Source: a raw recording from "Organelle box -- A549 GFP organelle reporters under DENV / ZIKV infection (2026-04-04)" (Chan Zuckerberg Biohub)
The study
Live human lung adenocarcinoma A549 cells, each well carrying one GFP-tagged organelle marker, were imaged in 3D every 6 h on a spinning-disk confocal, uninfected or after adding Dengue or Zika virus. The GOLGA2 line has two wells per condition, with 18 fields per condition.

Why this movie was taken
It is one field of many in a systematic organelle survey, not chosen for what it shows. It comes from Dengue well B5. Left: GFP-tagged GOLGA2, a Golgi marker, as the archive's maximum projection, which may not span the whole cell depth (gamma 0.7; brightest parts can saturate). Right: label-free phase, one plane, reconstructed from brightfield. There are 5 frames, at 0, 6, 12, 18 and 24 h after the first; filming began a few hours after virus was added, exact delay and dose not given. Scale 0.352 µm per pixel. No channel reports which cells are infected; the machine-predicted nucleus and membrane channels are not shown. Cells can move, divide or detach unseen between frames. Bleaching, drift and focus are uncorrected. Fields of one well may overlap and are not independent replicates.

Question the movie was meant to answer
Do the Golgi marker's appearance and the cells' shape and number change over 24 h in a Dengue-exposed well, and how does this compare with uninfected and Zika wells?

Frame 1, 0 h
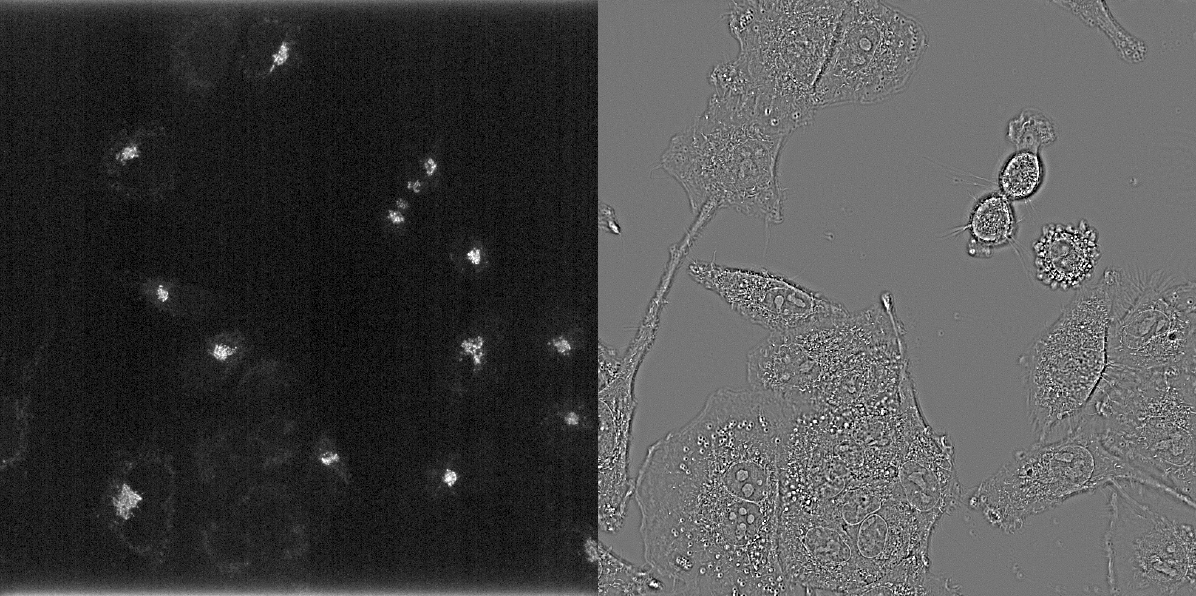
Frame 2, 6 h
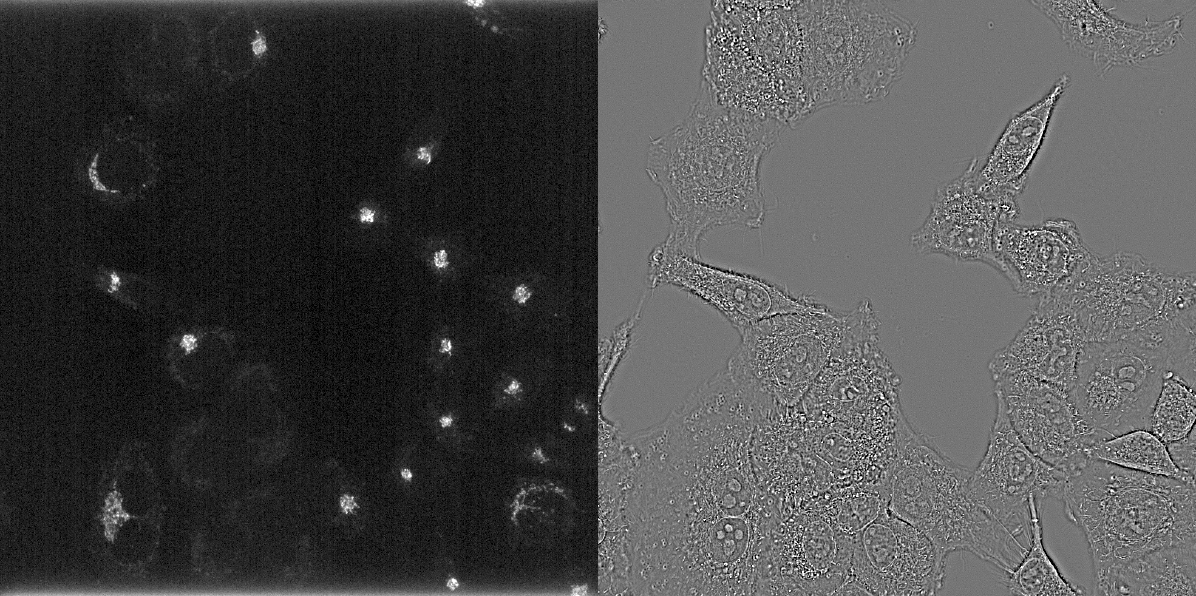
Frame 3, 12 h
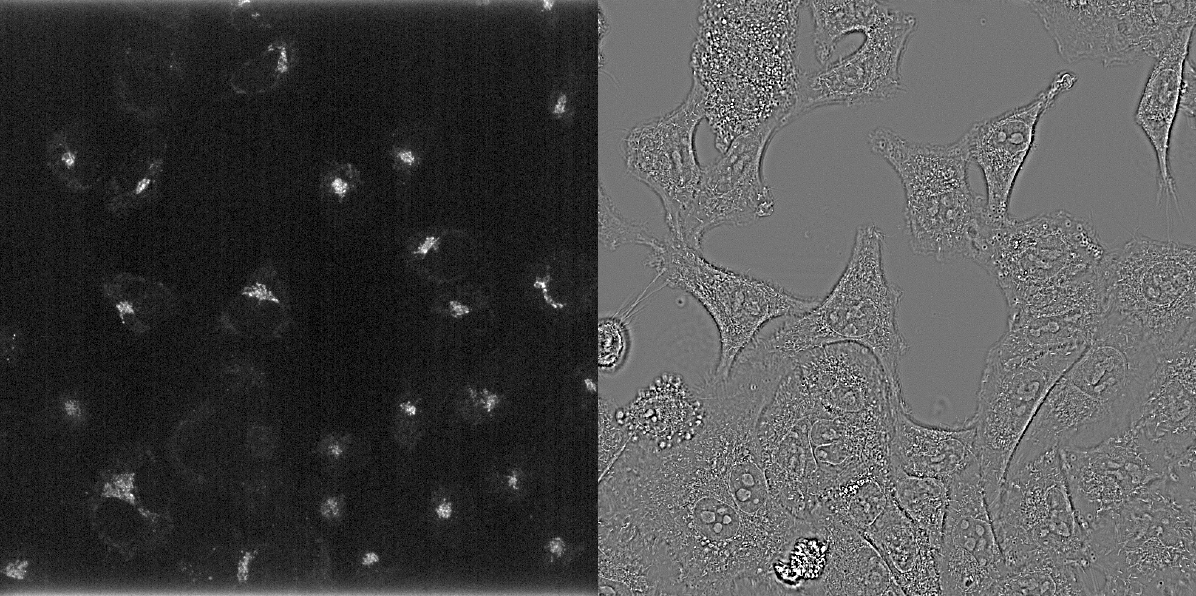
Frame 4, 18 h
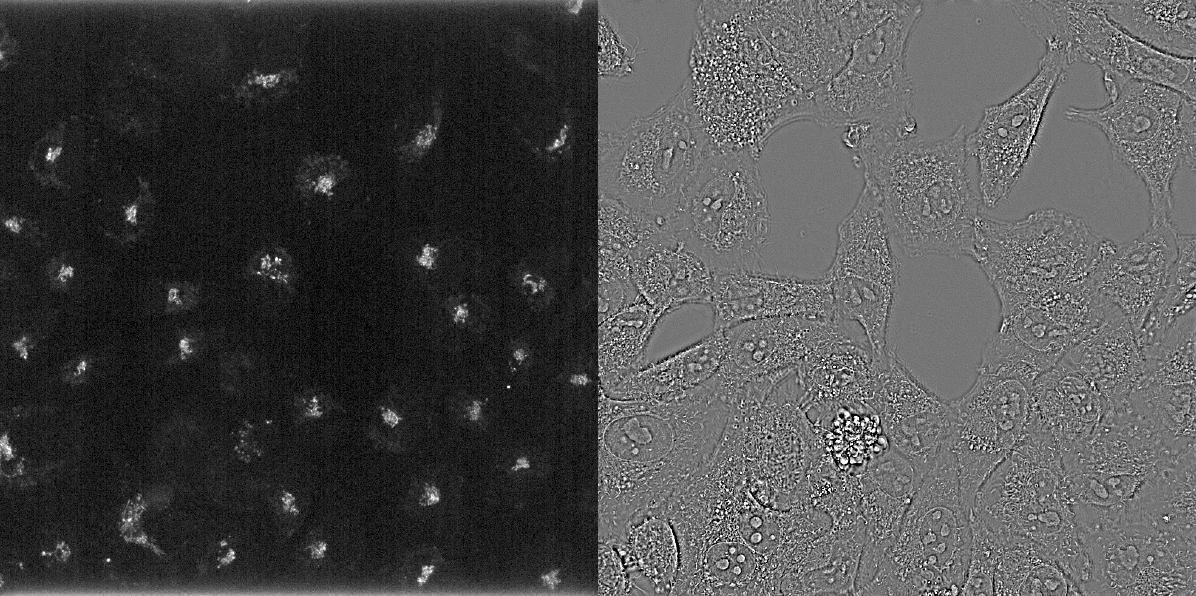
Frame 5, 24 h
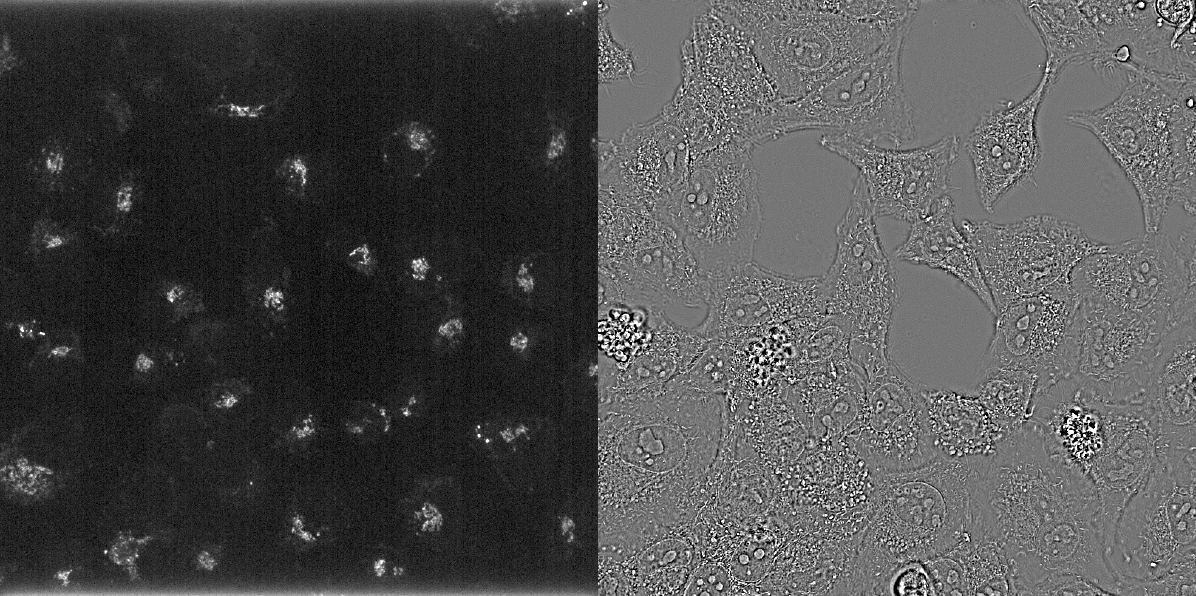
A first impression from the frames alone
The cis-Golgi loosens across the population between 12 and 18 h but stays beside the nucleus. Frames: GOLGA2 clusters are dense through 12 h, looser at 18 h and open and granular at 24 h (typical fill of the outline about 85%, 76% and 68% in the notes). Most remain single juxtanuclear clusters. The change looks graded across many cells, not confined to a few fragmented ones, and most loosened cells are still flat and attached. The notes report similar loosening in a second field of this well and in Zika fields, but not in two uninfected fields. Inference: stacks may lose lateral linkage while still being gathered at the centre, an earlier state than the full GM130 dispersal reported for late flavivirus infection. A field-wide graded shift could mean near-synchronous infection, or a shared signal such as interferon or stress also acting on uninfected neighbours.

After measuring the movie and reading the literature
Dengue-exposed cells' Golgi gradually loosens without scattering
In three dengue-exposed fields the Golgi was open and grainy in 58 of 88 measured cells after a day, up from 32 of 114 measurements in the first 6 hours, while in two uninfected fields only 8 of 52 looked like this.

What cannot be tested comes first: no channel marks infected cells, so this movie cannot say whether virus inside a cell, or a signal from its neighbours, changes its Golgi.

What is seen is a change of form. The Golgi of these A549 cells is a dense patch, by eye beside the nucleus. In this dengue-exposed field it becomes granular, gapped or ring-like by 24 h, yet remains gathered. Median fill of its outline goes 0.80, 0.83, 0.83, 0.76, 0.66, close to the first reader's figures. Over three dengue fields from two wells, loose Golgi rise from 32 of 114 in the first two frames to 58 of 88 at 24 h. In two uninfected fields they go from 23 of 71 to 8 of 52. The two groups start alike. One Zika field leans the same way without being conclusive.

Three points need narrowing. The change is gradual from about 12 h; no 12-18 h comparison is significant. Loosening includes some splitting: 64 of 88 dengue Golgi at 24 h are essentially one piece, although 85 of 88 are still cohesive. And 30 of 88 are not loose, so 'most' is right but 'all' is not.

Could the imaging have produced it? The archive's maximum projection may not span the cell, so a change in cell height could alter how a Golgi projects; without the volumes this is untested, but Golgi with small outlines loosen too. Blurring late frames alone would hide the effect, but spots are not wider early, and blurring every frame equally keeps it in all three dengue fields and neither control. Scaling brightness barely matters, and adjusting for brightness, saturation and size leaves a dengue-specific late fall of 0.15. Less favourable: among unsaturated Golgi the fall is significant in one of three dengue fields (pooled p=0.016), one field loses significance at a low threshold, and control Golgi become slightly fuller, which widens the gap.

Crowding and rough, dying-looking cells do not track with loosening. One broad peak describes the late cells, but the test would often miss 20-30% spared cells, so synchrony and bystander effects stay open.

The likeliest cause, by inference, is an early or mild form of the GM130 expansion reported at 48 h in dengue and Zika infection of other cells (PMC8648732). Unlinked stacks, swelling or a G2 delay would look similar. The record reports no Golgi result. New here is the live course in A549 and the still-gathered state. All 54 fields, with an infection stain, would decide it.

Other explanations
1. Graded shift including uninfected neighbours (interferon, stress, NS1): about 13%, untestable without an infection marker. At 24 h one component is preferred (BIC -68.0 vs -58.4), but a simulated mixture with 20-30% spared cells is recognised in only 8-33% of runs. 30 of 88 dengue Golgi are not loose at 24 h. Neighbours are not significantly alike (p=0.14).
2. Focus or resolution: about 7%. Blurring late frames alone by sigma 1 px nearly restores early fill (0.66 to 0.79). Against: spot widths 0.69-0.89 µm early, 0.79 late; blurring all frames equally leaves the fall in 3 of 3 dengue fields (p=0.003-0.01) and none in controls. For: phase contrast rises in infected fields more than in controls (11.6 to 15.6 vs 11.3 to 11.4 and 12.0 to 13.6), which may be focus or cell texture.
3. Saturation or dimming: about 5%. Intensity scaling of 0.7 or 1.3 moves main fill by at most 0.03; adjusted regression keeps the effect. For: the weak unsaturated subset.
4. Crowding: about 3%. No correlation with neighbours (rho -0.02); control B4 goes from 20 to 31 Golgi without loosening.
5. Cell cycle: about 5%. Excluding dispersed Golgi keeps the trend. G2 ribbon unlinking, which can stay near the nucleus, was not tested.
6. Well or position effect: cannot be excluded with two wells per condition; both pairs agree.
These overlap and are rough judgements.

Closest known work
Nearest: PMC8648732 (opened, selected passages). Dengue and Zika in BHK-21, Vero E6 and mosquito cells, fixed 48 hpi, MOI 3. GM130 (the GOLGA2 protein) goes from a dotted mark near the nucleus to an expanded or diffuse monensin-like pattern; secreted dengue NS1 alone does it; GOLGA2 mRNA is up at 24 hpi. Same: virus, marker protein, direction. Differs: fixed, late, other cells. Left as new: a live 6-hourly course in A549 with uninfected wells, in which 85 of 88 Golgi stay cohesive at 24 h of filming.
PMC7925091 (opened, selected passages): Golgi fragmentation in HCV-infected cells, and at 48 h in Zika-infected U937 macrophages and Huh7 cells, with envelope staining. Same kind of outcome; different virus or cells and a fixed endpoint.
PMC10754076 and PMC9640912 (opened, searched for 'Golgi' only): live ER remodelling by flaviviruses; no Golgi time course in the passages found.
PMC9263219 (not opened; abstract opening): Golgi ribbon unlinks in G2; bears on the cell-cycle rival.

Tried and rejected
- Brightness and clipping: scaling intensity barely changes fill; adjusting for peak, saturation and hull size leaves the effect. Splitting by saturation was mixed: unsaturated Golgi fall significantly in 1 of 3 dengue fields, pooled p=0.016.
- Focus: a late-only blur could mimic it; spot widths and equal blurring of all frames argue against it.
- Threshold: 50% keeps all three dengue fields; 25% loses DENV2_6.
- Crowding, rough dying-looking cells, dispersed Golgi: no association, or no change on exclusion.
- One peak versus two: one favoured at 24 h, test weak.
- Spatial foci: not significant at 18 or 24 h.
- Zika: p=0.04, but bootstrap interval reaches +0.02 and not significant at other thresholds or blurs; not claimed.
- Single-cell tracking across 6 h gaps, blinded scoring and nucleus distance: not done.
- Literature on interferon or bystander Golgi loosening in flavivirus infection: nothing matching found.

